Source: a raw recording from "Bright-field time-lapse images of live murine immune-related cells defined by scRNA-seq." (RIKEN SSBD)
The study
The depositors filmed single live mouse cells, then isolated them with an automated cell picker and profiled them by single-cell RNA sequencing, which gave each cell its type. One set covers three cell lines (T cell, leukemia, hematopoietic progenitor), apparently imaged as a mixture (inferred from the file name); the other covers primary blood CD4+ T, CD8+ T and B cells.

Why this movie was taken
It is one of many recordings collected to pair the live appearance of a cell with its sequencing-defined type. This cell was typed as the hematopoietic progenitor line. No treatment, stimulus or control is recorded; medium, temperature and substrate are unknown. Label-free greyscale bright field, Nikon Ti2-E, 20x objective, one focal plane; brightness is optical contrast and depends on focus, not a reporter. Single panel, 30 frames, 1 min apart, 0 to 29 min. The field is a 32 x 32 µm crop, enlarged 4x to 0.08 µm per pixel, with fixed contrast and no frames dropped or averaged. The crop appears re-centred on the cell in each frame (inferred), so travel across the dish cannot be read. No structure inside the cell is labelled. It was not chosen for any event and may be uneventful.

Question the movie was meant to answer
What do the outline, size and internal bright-field texture of this cell look like over 29 min, and do they change?

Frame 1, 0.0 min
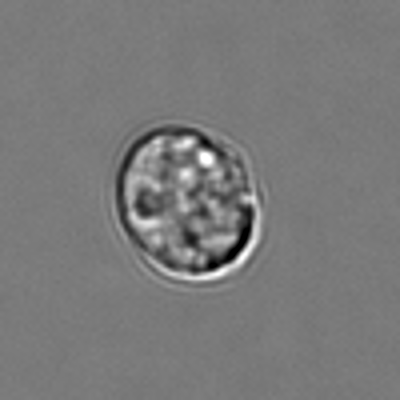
This hematopoietic progenitor is intact and rounded, about 11 by 12 µm, with a closed, smooth outline consistent with a live cell held under cortical tension. Progenitor lines of this kind generally grow in suspension or weakly attached. A thin actomyosin cortex beneath the membrane pulls such a cell toward a sphere, and local changes in cortical strength or actin assembly let it bulge, ruffle or polarise. Inside, a large nucleus usually fills much of the volume, with mitochondria, endosomes, lysosomes and lipid droplets crowded into the remaining cytoplasm.

Contrast here comes from refractive index and focus. The coarse, grainy interior shows many optically dense or vesicular bodies, but no nuclear boundary can be drawn with confidence. One highly refractile granule near the margin is probably a lipid droplet or lysosome; the dark, rounded body about 2 µm across on the opposite side could be a vacuole or a nucleolus. Along one flank, the cell edge extends beyond the dark rim as a thin, grainy margin ending at a small notch, possibly a shallow bulge or ruffle. There is no cleavage furrow, long protrusion or widespread blebbing.

With no stimulus recorded, the movie tests how stable this shape and organelle arrangement are at rest.

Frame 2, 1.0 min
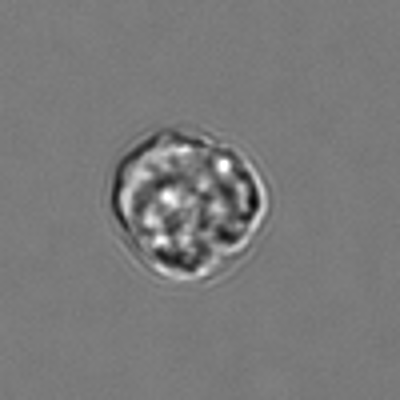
The progenitor's cortex is reshaping actively: within one minute the smooth oval has become an angular, lobed outline, with a low peak on one side and an indentation between two rounded bulges on the other. Overall width stays near 12 µm, which argues against marked swelling or shrinkage and for redistribution of cytoplasm at roughly constant volume. Probably actomyosin tightens in some patches while neighbouring, weaker or actin-rich patches bulge outward; such fluctuations occur in other weakly attached blood cells without a stimulus.

The flank notch is gone and the new cleft lies farther around the margin. It may have travelled there or formed separately, and one-minute sampling cannot tell. The cleft is one-sided, so it is not evidence of cytokinesis.

The organelles also shift: a refractile granule, probably the same one, remains near the margin, but the 2 µm dark body is no longer recognisable. Internal flow, cell rolling or a focus change could each explain this.

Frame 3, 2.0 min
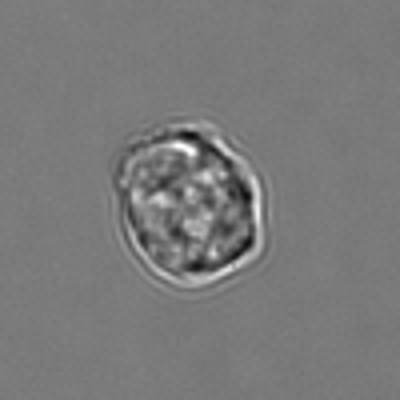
The progenitor has undone its cleft within a minute: the two bulges have merged into a continuous, gently convex margin. Such quick reversal supports a transient cortical fold and further weakens cytokinesis as an explanation. Local actomyosin tension probably relaxed and internal pressure pushed the membrane back out, although rolling could have turned the fold out of view.

Deformation continues on the opposite side. Around the former low peak the margin has become a broad cap, and the cell is now slightly elongated, about 13 by 12 µm. Beneath the cap, a strongly refractile crescent separates the granular interior from a smoother rim. This may be a shallow bulge holding organelle-poor cytoplasm, either a bleb or an actin-rich ruffle. A small notch marks one end of this region.

The highly refractile marginal granule can no longer be identified, and the interior looks finer and lower in contrast. Organelle movement, rotation or refocusing could explain this, so it is not evidence of granule loss.

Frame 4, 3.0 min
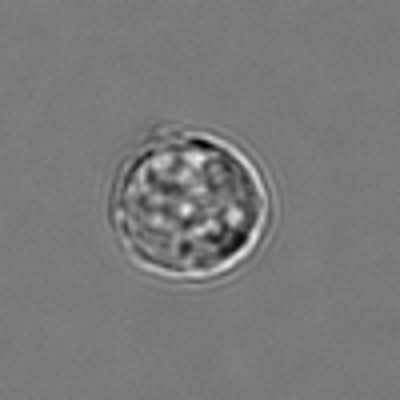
The progenitor has pulled its cap back in and rounded up, going from about 13 by 12 µm to nearly circular at about 12 µm across. The refractile crescent beneath the cap is gone, and granular cytoplasm now reaches close to the membrane there. This fits a short-lived bulge reabsorbed by the cortex: in other cells, a bleb rebuilds actin under its detached membrane and myosin draws it back within a minute or two. A ruffle folding back, or the bulge rolling out of view, would look similar.

Recovery is incomplete at that site, where the rim is still broken and a faint, thin flap extends just beyond it, probably leftover membrane or a small new ruffle. The angular corners on the opposite flank have also smoothed, so tension now looks more even around the cell.

The interior shows sharper granules, including a distinct central one, but none can be matched securely to earlier frames; rotation or refocusing could account for this.

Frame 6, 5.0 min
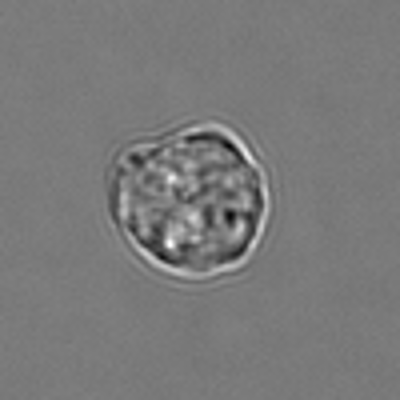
The progenitor's rounding was brief: within a minute the cortex deformed again, drawing the cell into an oval of about 13 by 11 µm with a new bulge on the flank beside the broken rim. A refractile arc set the granular interior apart from this smoother margin, as in the earlier cap, suggesting organelle-poor cytoplasm pushed out as a bleb or held in an actin-rich ruffle.

By 5 min that margin has narrowed and the cell is again about 12 µm each way, but its outline is lobed. A low peak now stands beside a rounded shoulder, with a shallow dip between them near the earlier flap. Repeated remodelling around this flank hints at a locally weaker or more actin-active cortex, though rolling could bring different surface into view. The similar overall size still favours redistribution over swelling.

Dark bodies recur in the same part of the interior, but their changing form prevents secure tracking.

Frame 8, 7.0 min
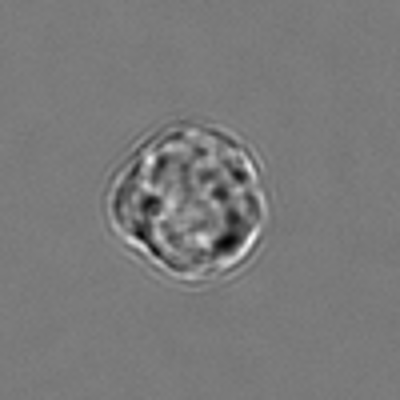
The progenitor keeps remodelling its cortex, and the site of deformation has moved. By 6 min the dip between the peak and shoulder had filled into a smooth, broad cap with a paler rim outside the granular interior, while the opposite margin had straightened into flat facets. By 7 min the cap has narrowed and the cell is diamond-shaped, with a blunt bulge on one flank beside a new shallow concavity. Probably the cortex tightens along the flat or indented stretches and cytoplasm is pushed into the corners between them. Width stays near 12 µm, so net swelling remains unlikely. Deformation on the formerly smooth side weakens my idea of one persistently weak flank, unless the cell has rolled.

Several dark bodies, up to about 2 µm, now lie mostly around a finer-textured centre. They may be vacuoles or other organelles displaced around the nucleus, but refocusing or rotation could reveal the same pattern. A dark body about 1 µm across lies in roughly the same region at each minute, but the granules around it do not recur with it, so a different organelle could be there each time.

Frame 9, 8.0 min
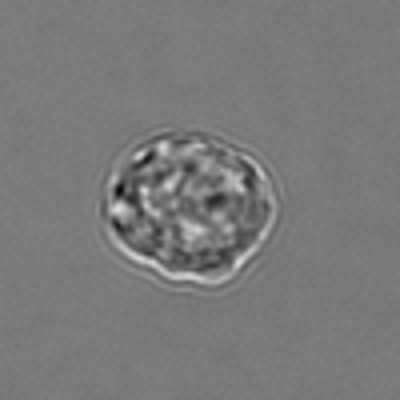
The progenitor's cortex has traded its diamond shape for a broad oval, about 13.5 by 12 µm, and has pushed out a new low bulge. The former peak has flattened. On the opposite margin, a lobe about 6 µm wide and 1 µm high now sits between two shallow concavities. One concavity lies near the dip seen at 7 min, so that dip may have shifted along the margin or been replaced.

A smooth, granule-free wedge lies beneath part of the lobe, again fitting cytoplasm pushed into a weakly held patch of cortex ahead of the organelles, or a ruffle seen edge-on. The slightly larger outline could reflect mild flattening or a different viewing angle, and need not mean swelling.

The organelles have also rearranged: the large dark body near the margin is gone, and the dark ring around the finer centre is less evident, weakening my suggestion of organelles displaced around the nucleus. A dark, elongated body lies near the position of the earlier roughly 1 µm one, but its surroundings have changed too much to call them the same organelle. Rotation or refocusing could explain the internal changes.

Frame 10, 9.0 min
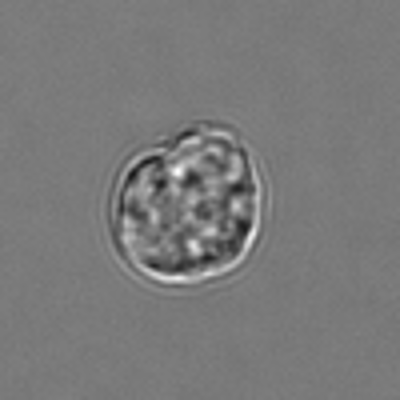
The progenitor has reabsorbed its low lobe and pushed out a more complex protrusion on the opposite margin, so cortical activity has switched sides within a minute. The former lobe and its two concavities are now one smooth, rounded edge, probably because the cortex tightened there. The new protrusion is about 6 µm wide and rises 1.5-2 µm, with a sharp notch on one side and a smaller step on the other.

Several short refractile arcs within it suggest folded membrane or a few overlapping small bulges. That favours an actin-driven ruffle or a cluster of blebs over the single smooth caps seen earlier, though one focal plane cannot separate these. Its texture continues into the cell body, and no neck cuts it off, so this does not look like division.

The cell has narrowed by 1.5-2 µm across, to under 12 µm, but lengthened by 1-2 µm toward the protrusion, leaving its projected area within about 3%. That fits cytoplasm squeezed from the flanks into the protrusion better than volume loss, although rolling could swap the axes too. A bright granule sits near the protrusion's base, and no dark body can be matched securely with an earlier one.

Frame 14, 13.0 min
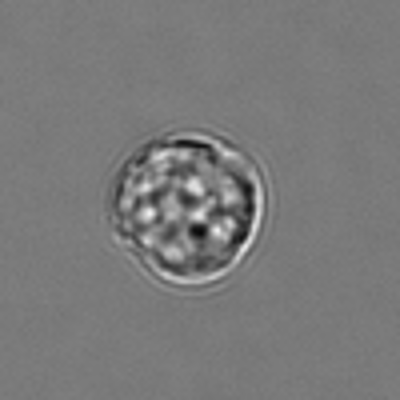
The progenitor's cortex reabsorbed the complex protrusion within a minute and then went through another cycle of tightening and bulging. By 10 min the cell was nearly round, with one flattened flank. At 11 min it was boxy, about 12.5 by 11 µm, with straight facets between blunt corners, probably where tension pulled flat stretches taut. At 12 min it had rounded again and pushed out a small, clear bulge about 2.5 µm wide and 1 µm high, beside a dented region on the neighbouring margin.

That bulge is the best bleb candidate so far: it holds no granules, and a dark boundary runs beneath it, as expected if membrane lifted off the cortex. A thin ruffle remains possible. By 13 min it has flattened into a low, granule-poor wedge, consistent with retraction, and the cell is almost circular, about 11.5 µm across. A tiny flap remains on the opposite flank.

Interior granules look sharper than at 10 min, but focus also changed, so this does not show granule accumulation.

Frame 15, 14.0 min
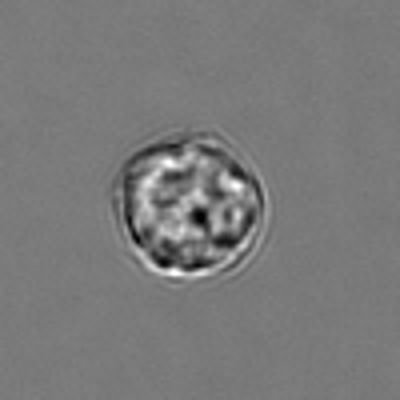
The progenitor has finished pulling in the low bulge left at 13 min: granular cytoplasm now lies close beneath the membrane where the granule-poor wedge was. This completes the rise and fall of the bleb candidate in about two minutes, a pace typical of bleb retraction in other cells, which takes 1-2 min (PMC4632591), though a folding ruffle would also fit.

The cortex has meanwhile drawn the nearly circular cell into a mildly faceted shape, with straighter flanks meeting at a low, blunt peak where the dark rim is interrupted. Tension is probably uneven again, with the peak a small weak or actin-rich patch. The flap is gone from its former site; a faint margin farther along that flank could be the same membrane, shifted. Width remains about 11.5 µm, giving no sign of net swelling.

One compact dark body, just over 1 µm across, lies about 1 µm from a similar body at 13 min and may be the same one, but the granules around it cannot be matched. Slight rotation, internal flow or refocusing could explain this.

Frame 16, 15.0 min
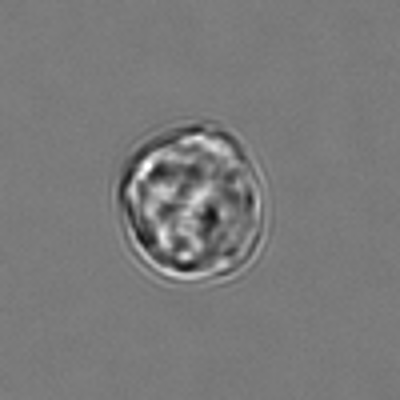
The progenitor's cortex has let the low peak from 14 min grow into a rounded cap, stretching the cell along that axis from about 11 to 12 µm while its width stays near 11.5 µm. This supports the earlier guess that the interrupted rim marked a weak or actin-rich patch: internal pressure or actin assembly probably pushed the membrane out there. A strongly refractile band now lines the cap and the adjoining flank, but mottled cytoplasm continues beneath it, so this looks more like a broad cortical bulge than a clear bleb. The faint outer margin on that flank is gone, and a low corner with a thin, smooth rim now occupies the site, possibly the same membrane drawn back into the outline.

The compact dark body probably persists near the centre, shifted just under 1 µm and more elongated. The coarse pattern around it also partly carries over, more than in any earlier minute, so large rolling is less likely here and the cap is probably a real outward deformation. A bright granule near the opposite flank has disappeared, though refocusing or a small tilt could explain that.

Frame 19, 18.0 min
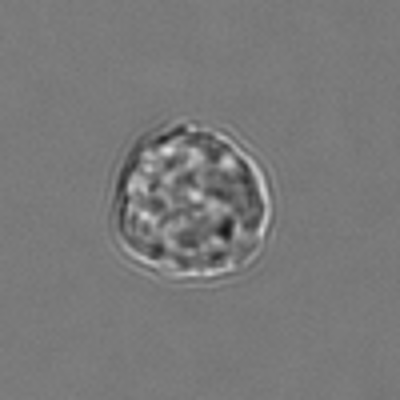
The progenitor's cortex has kept redistributing tension, turning the 15 min cap into facets, then an indentation, then a new bulge elsewhere. By 16 min part of the cap had flattened between blunt corners, probably as the cortex tightened there. At 17 min a lower flank was drawn into a shallow concavity; by 18 min a smooth, granule-poor wedge occupies that region, with a break in the rim beside it. This fits cytoplasm pushing into locally weakened cortex as a bleb, although a ruffle or rolling could look similar. A small peak with an interrupted rim has also formed on another side. Overall width remains about 12 µm.

At 17 min, vesicle-like bodies, including one ringed body, lay mainly around a finer-textured centre, possibly the nucleus. By 18 min granules overlie much of that centre, so rolling or refocusing is as likely as organelle transport. A compact dark body lies about 3 µm from the 17 min one, too far to match securely.

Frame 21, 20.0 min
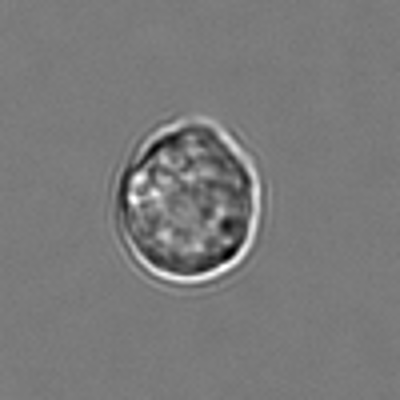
The progenitor's cortex has reabsorbed the 18 min wedge and drawn the cell into an egg shape. At 19 min the cell was still about 12 µm each way but multi-lobed: granular material had entered the wedge region, consistent with a bulge being refilled and pulled in, while refractile crescents appeared beneath a low bulge on the opposite flank and under a dent near the former small peak. By 20 min most of these lobes had merged into a smooth outline of about 13 by 11 µm. Its tapered end lies near that peak, between two flattened flanks where tension is probably higher, squeezing cytoplasm into the taper. A small step with bright granules beside it remains on one flank. One such frame does not establish migratory polarity.

A compact dark body about 1 µm across lies within roughly 1 µm of the same place at 18, 19 and 20 min, but the texture around it is replaced each minute, so it need not be one organelle and rolling cannot be excluded. The finer-textured centre is visible again, but focus has also shifted, as the thicker rim suggests.

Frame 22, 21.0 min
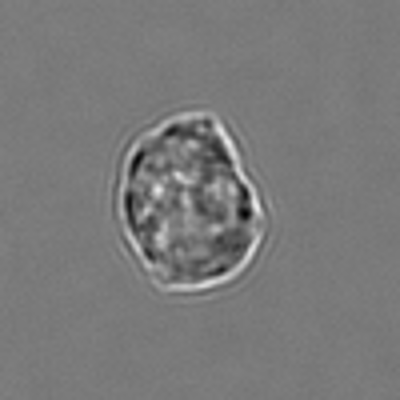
The progenitor's cortex has broken the smooth egg shape into a longer, angular one, about 14 by 11.5 µm, the most elongated so far. The flattened flank beside the taper has drawn in to a shallow concavity, leaving the taper as a sharp, lopsided corner. Blunt corners have also formed at the concavity's far end and on the opposite lower margin, and the rim is faint or interrupted at both. This again fits taut cortex along the straight or indented stretches pushing cytoplasm into weaker or actin-rich corners. With several corners at once, the taper looks less like the start of a single migratory front.

The step on the other flank has smoothed out, and its cluster of bright granules is no longer recognisable. A compact dark body lies close beneath the membrane about 1.5 µm from the one at 20 min, but the surrounding texture has changed and the two cannot be matched. The projected area grew only about 5%, which elongation or flattening can explain, so swelling remains unlikely.

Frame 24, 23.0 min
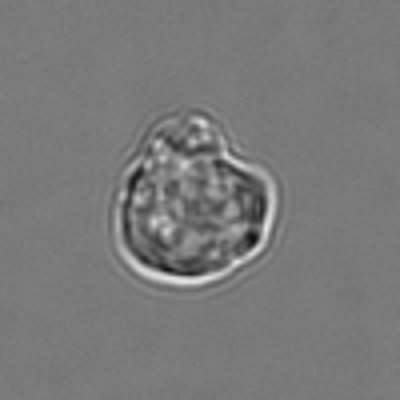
The progenitor has turned its taper into its largest protrusion so far. By 22 min the blunt corners had rounded off and cytoplasm had filled a broad, granular lobe about 8 µm across, set off by a shallow waist, making the cell about 15 µm long. By 23 min the lobe is narrower, about 6.5 µm wide and 3-3.5 µm high, while the body has widened from about 11.5 to 12.5 µm. The cortex is probably tightening around the lobe's base, with some cytoplasm returning to the body, though rolling could contribute. The projected area at 22 min is about 12-14% above that at 0 min, the largest so far, which flattening or a side-on view can explain without swelling.

The lobe now has a faint, uneven rim, bright granules or folds and a dark arc across its base, favouring a ruffle or clustered blebs over one clear bleb. Its broad base and unequal size argue against division.

I dismissed the taper too readily at 21 min: growth at this end makes brief polarity more plausible, but migration cannot be judged. A dark body lies near the membrane, but it cannot be linked to the one at 21 min.

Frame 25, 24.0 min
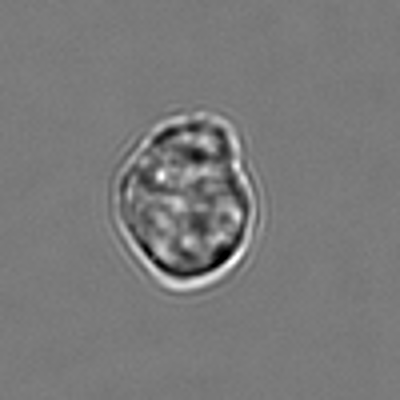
The progenitor has merged most of its lobe into the body instead of simply pulling it back. The tip is still about 14 µm from the opposite pole, but the body has narrowed from about 12.5 to 11 µm, and one side of the waist has filled into a straight flank, leaving a small notch on the other. Probably the cortex tightened around the body and pushed cytoplasm into the lobe's base, reversing the return flow I suggested at 23 min, although rolling could also narrow the outline. Near-complete loss of the waist further weakens division.

The lobe's faint, folded rim is now smooth and dark-lined like the rest of the cell, as expected if cortex has rebuilt there, but refocusing could sharpen it too. Within it, the dark arc has given way to a compact dark body about 1 µm across, perhaps a vacuole or remaining fold. Near the opposite pole a dark patch lies over 2 µm from the body seen there at 23 min and merges with the thick dark rim, so it may be only the edge of the cell.

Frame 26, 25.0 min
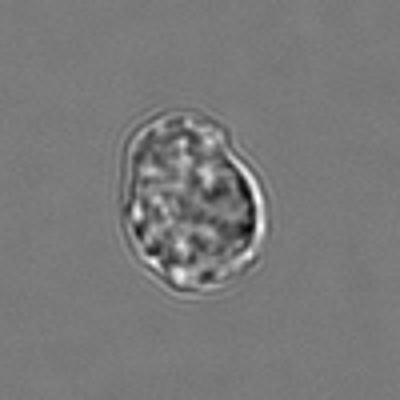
The progenitor is remodelling cortex at both poles while staying elongated, about 14 by 11 µm. At the lobe end, the tip has widened into a rounded shoulder on one side, the waist there is a shallow hollow again, and the notch on the other flank lies closer to the tip. Below that notch the flank has swollen into a smooth, taut-looking curve, probably filled by cytoplasm displaced from elsewhere.

At the opposite pole, the smooth, dark-lined margin has become a low, uneven bulge with bright granules, a small dark body and a step at one end. This suggests a ruffle or small clustered blebs, and activity at both ends weakens the idea of a stable front.

The lobe's rim is faint and grainy once more, so its smooth edge at 24 min is weak evidence for rebuilt cortex; tilt or refocusing may explain it. None of the dark bodies now visible can be matched with an earlier one, because the whole interior pattern has changed.

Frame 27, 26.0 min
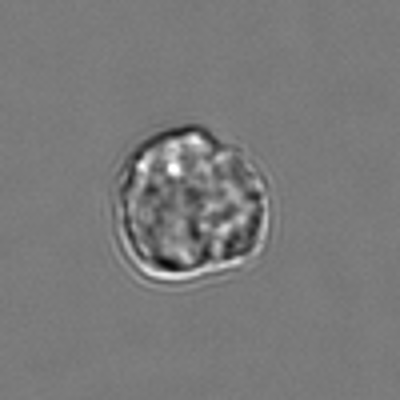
The progenitor has lost its elongated shape within a minute, shortening from about 14 to 12 µm while widening from 11 to 12 µm. The cortex probably contracted along the long axis and cytoplasm from the lobe flowed back into the body, although rolling to an end-on view could also shorten the outline. This collapse argues against my 23 min suggestion of polarity becoming established; at most it was transient.

Tension remains uneven. The former lobe end is now a low peak, and beside it a notch sets off a rounded bulge with a faint, grainy rim, where the flank was smooth and taut a minute ago. This fits a ruffle or clustered blebs. The uneven bulge at the opposite pole has smoothed, leaving a shallow concavity roughly across from the notch. The two dents are shallow and the lobes unequal, so they do not establish a cleavage furrow.

A bright granule about 1 µm across now stands out near the peak, and coarse granules lie mainly behind the new bulge; rotation or refocusing could account for both.

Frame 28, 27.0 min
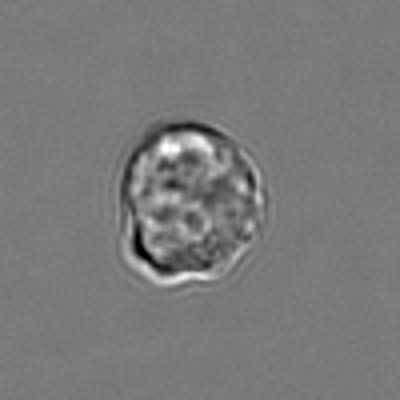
The progenitor's cortex has smoothed the former lobe end and moved its deformation to the opposite pole. The notch is gone, and the low peak and grainy bulge beside it now form one continuous dome with a dark rim. This reversal fits relaxation of a transient fold and retraction of a ruffle or clustered blebs, and adds to the evidence against a cleavage furrow there. A refractile crescent lies beneath the dome, with only a faint flap just outside one shoulder.

At the opposite pole, a blunt corner has formed between a shallow dent and a slightly drawn-in flank, while the margin beyond the dent has flattened. Probably taut cortex along these stretches squeezed cytoplasm into the corner. The cell is now about 13 by 11.5 µm, a small change that suggests redistribution, not swelling.

A ringed body about 2 µm across has come into view, possibly a vacuole and reminiscent of the one at 17 min, but rotation or refocusing could reveal it. Paired bright granules near the dome may include the 26 min granule.

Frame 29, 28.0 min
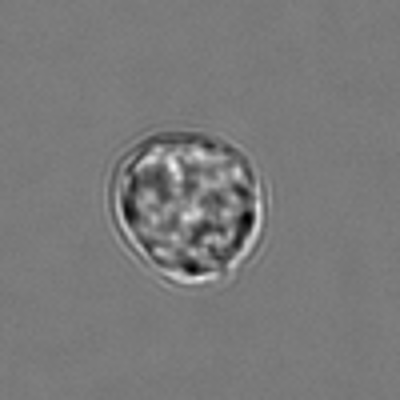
The progenitor has rounded up again, shortening from about 13 to 12 µm while staying about 11.5 µm wide. The cortex probably tightened over the dome, which is now flattened into a low facet, while the opposite pole relaxed. There the blunt corner has been drawn into a straight flank and the dent has filled into a gentle curve, so that dent was another transient fold. A small break in the rim, with a slight step, now lies beside the curve and may mark a weak patch of cortex or a leftover fold. The modest shortening needs no volume loss, since the cell could have thickened along the viewing axis.

The refractile crescent and paired granules beneath the dome have given way to finer granules and one elongated bright body about 2 µm long. The ringed body is lost, and dark patches lie beneath the membrane on both flanks and at the curved pole. Organelle movement, rolling or refocusing could explain these changes, so they do not show organelle formation or loss.

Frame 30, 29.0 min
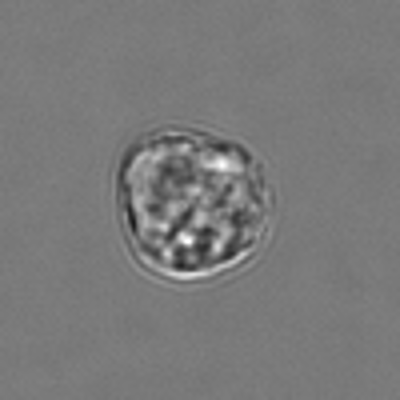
The progenitor ends the movie still remodelling its cortex, and the active site has moved to a flank. The rim break seen at 28 min has closed into a smooth curve, so it was probably a transient fold, although rolling could hide it. The neighbouring flank, smooth and sharply rimmed a minute ago, is now a low bulge about 7 µm long with a faint, grainy edge, suggesting a ruffle or clustered blebs. The flattened facet has rounded into a low dome, with a shallow dent between it and a blunt corner.

A refractile patch about 3 µm wide now lies beneath that corner, and a dark, rod-like feature of similar length crosses the interior. Both could be refocused organelles or folds.

At about 12 µm each way, the cell shows no clear net size change since 0 min. Its reversible shape changes, without division or obvious breakdown, fit a live, restless cortex; organelle changes remain unresolved.

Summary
This hematopoietic progenitor stayed intact and kept remodelling its surface for 29 min. Probably its actomyosin cortex tightened in some patches while internal pressure or actin assembly pushed weaker patches outward; cortex and actin were not labelled. The smooth oval at 0 min became lobed by 1 min, then nearly round at 3 min. Bulges, facets and shallow dents came and went at changing sites: a diamond shape at 7 min, a complex protrusion at 9 min, a granule-poor bleb candidate at 12 min that was reabsorbed by 14 min, and a broad cap at 15 min. The largest change began with an egg shape at 20 min. A granular lobe lengthened the cell to about 15 µm by 22 min and largely merged into the body at 24 min; the cell shortened to 12 µm by 26 min. This may be brief polarisation that was not sustained, though rolling could contribute. At 29 min the cell was roughly round, with a new grainy flank. It did not divide or visibly break down.

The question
The movie answers this partly. The outline is clear: it changes almost every minute between rounded, faceted and lobed, and these changes reverse (0, 7, 15, 24 and 29 min). Size is fairly clear in projection: the cell is about 11-12 µm across at both ends of the movie and reaches about 15 µm long at 22 min. Its projected area peaks there at about 12-14% above the start and returns to within about 10% of it, with no clear net growth or shrinkage. Volume cannot be measured without cell height. The interior stays coarse and granular, but its pattern of bright and dark bodies is replaced within a minute: frames one minute apart match little better than frames many minutes apart, except at 14-15 min. In a still, round leukemia cell from the same dataset the pattern stays recognisable for 29 min, so imaging noise alone does not cause this turnover. Turning in the image plane does not account for it, but rolling out of that plane, focus shifts and real organelle movement remain possible. One cell cannot show whether these features distinguish progenitors.

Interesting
1. The cell may have polarised briefly, from 20 to 26 min. At least two other progenitors in the dataset carry a knob or lobe at one pole for most or all of their movies, so this lobe could be a short-lived version of a migratory front or a uropod. Cultured human CD34+ progenitors polarise with actin at the front and adhesion proteins in a uropod (PMC2794375), and in zebrafish progenitors chance fluctuations in cortical contractility can trigger polarity (PMC4328143). Confidence is low to moderate. Labelled F-actin, myosin and CD44, filmed on fibronectin and on a non-adhesive surface with position retained, would test this.

2. Bulges may be of two kinds: granule-poor ones (12 and 18 min) and grainy, folded ones (9, 23 and 29 min). These could be blebs and actin ruffles. I am confident that their appearance differs, but not of the mechanism. Imaging membrane and actin every few seconds, with myosin or Arp2/3 inhibition, would separate them.

3. The interior rearranges as fast as the outline, so vigorous internal flow, or tumbling of a weakly attached cell, may accompany cortical activity. Only between 14 and 15 min did part of the pattern, with one compact dark body, carry over while a cap grew, which suggests that this cap at least was real deformation and not rolling. Confidence is low to moderate. Fast three-dimensional imaging with lysosome, lipid-droplet and nuclear dyes would separate flow from tumbling.

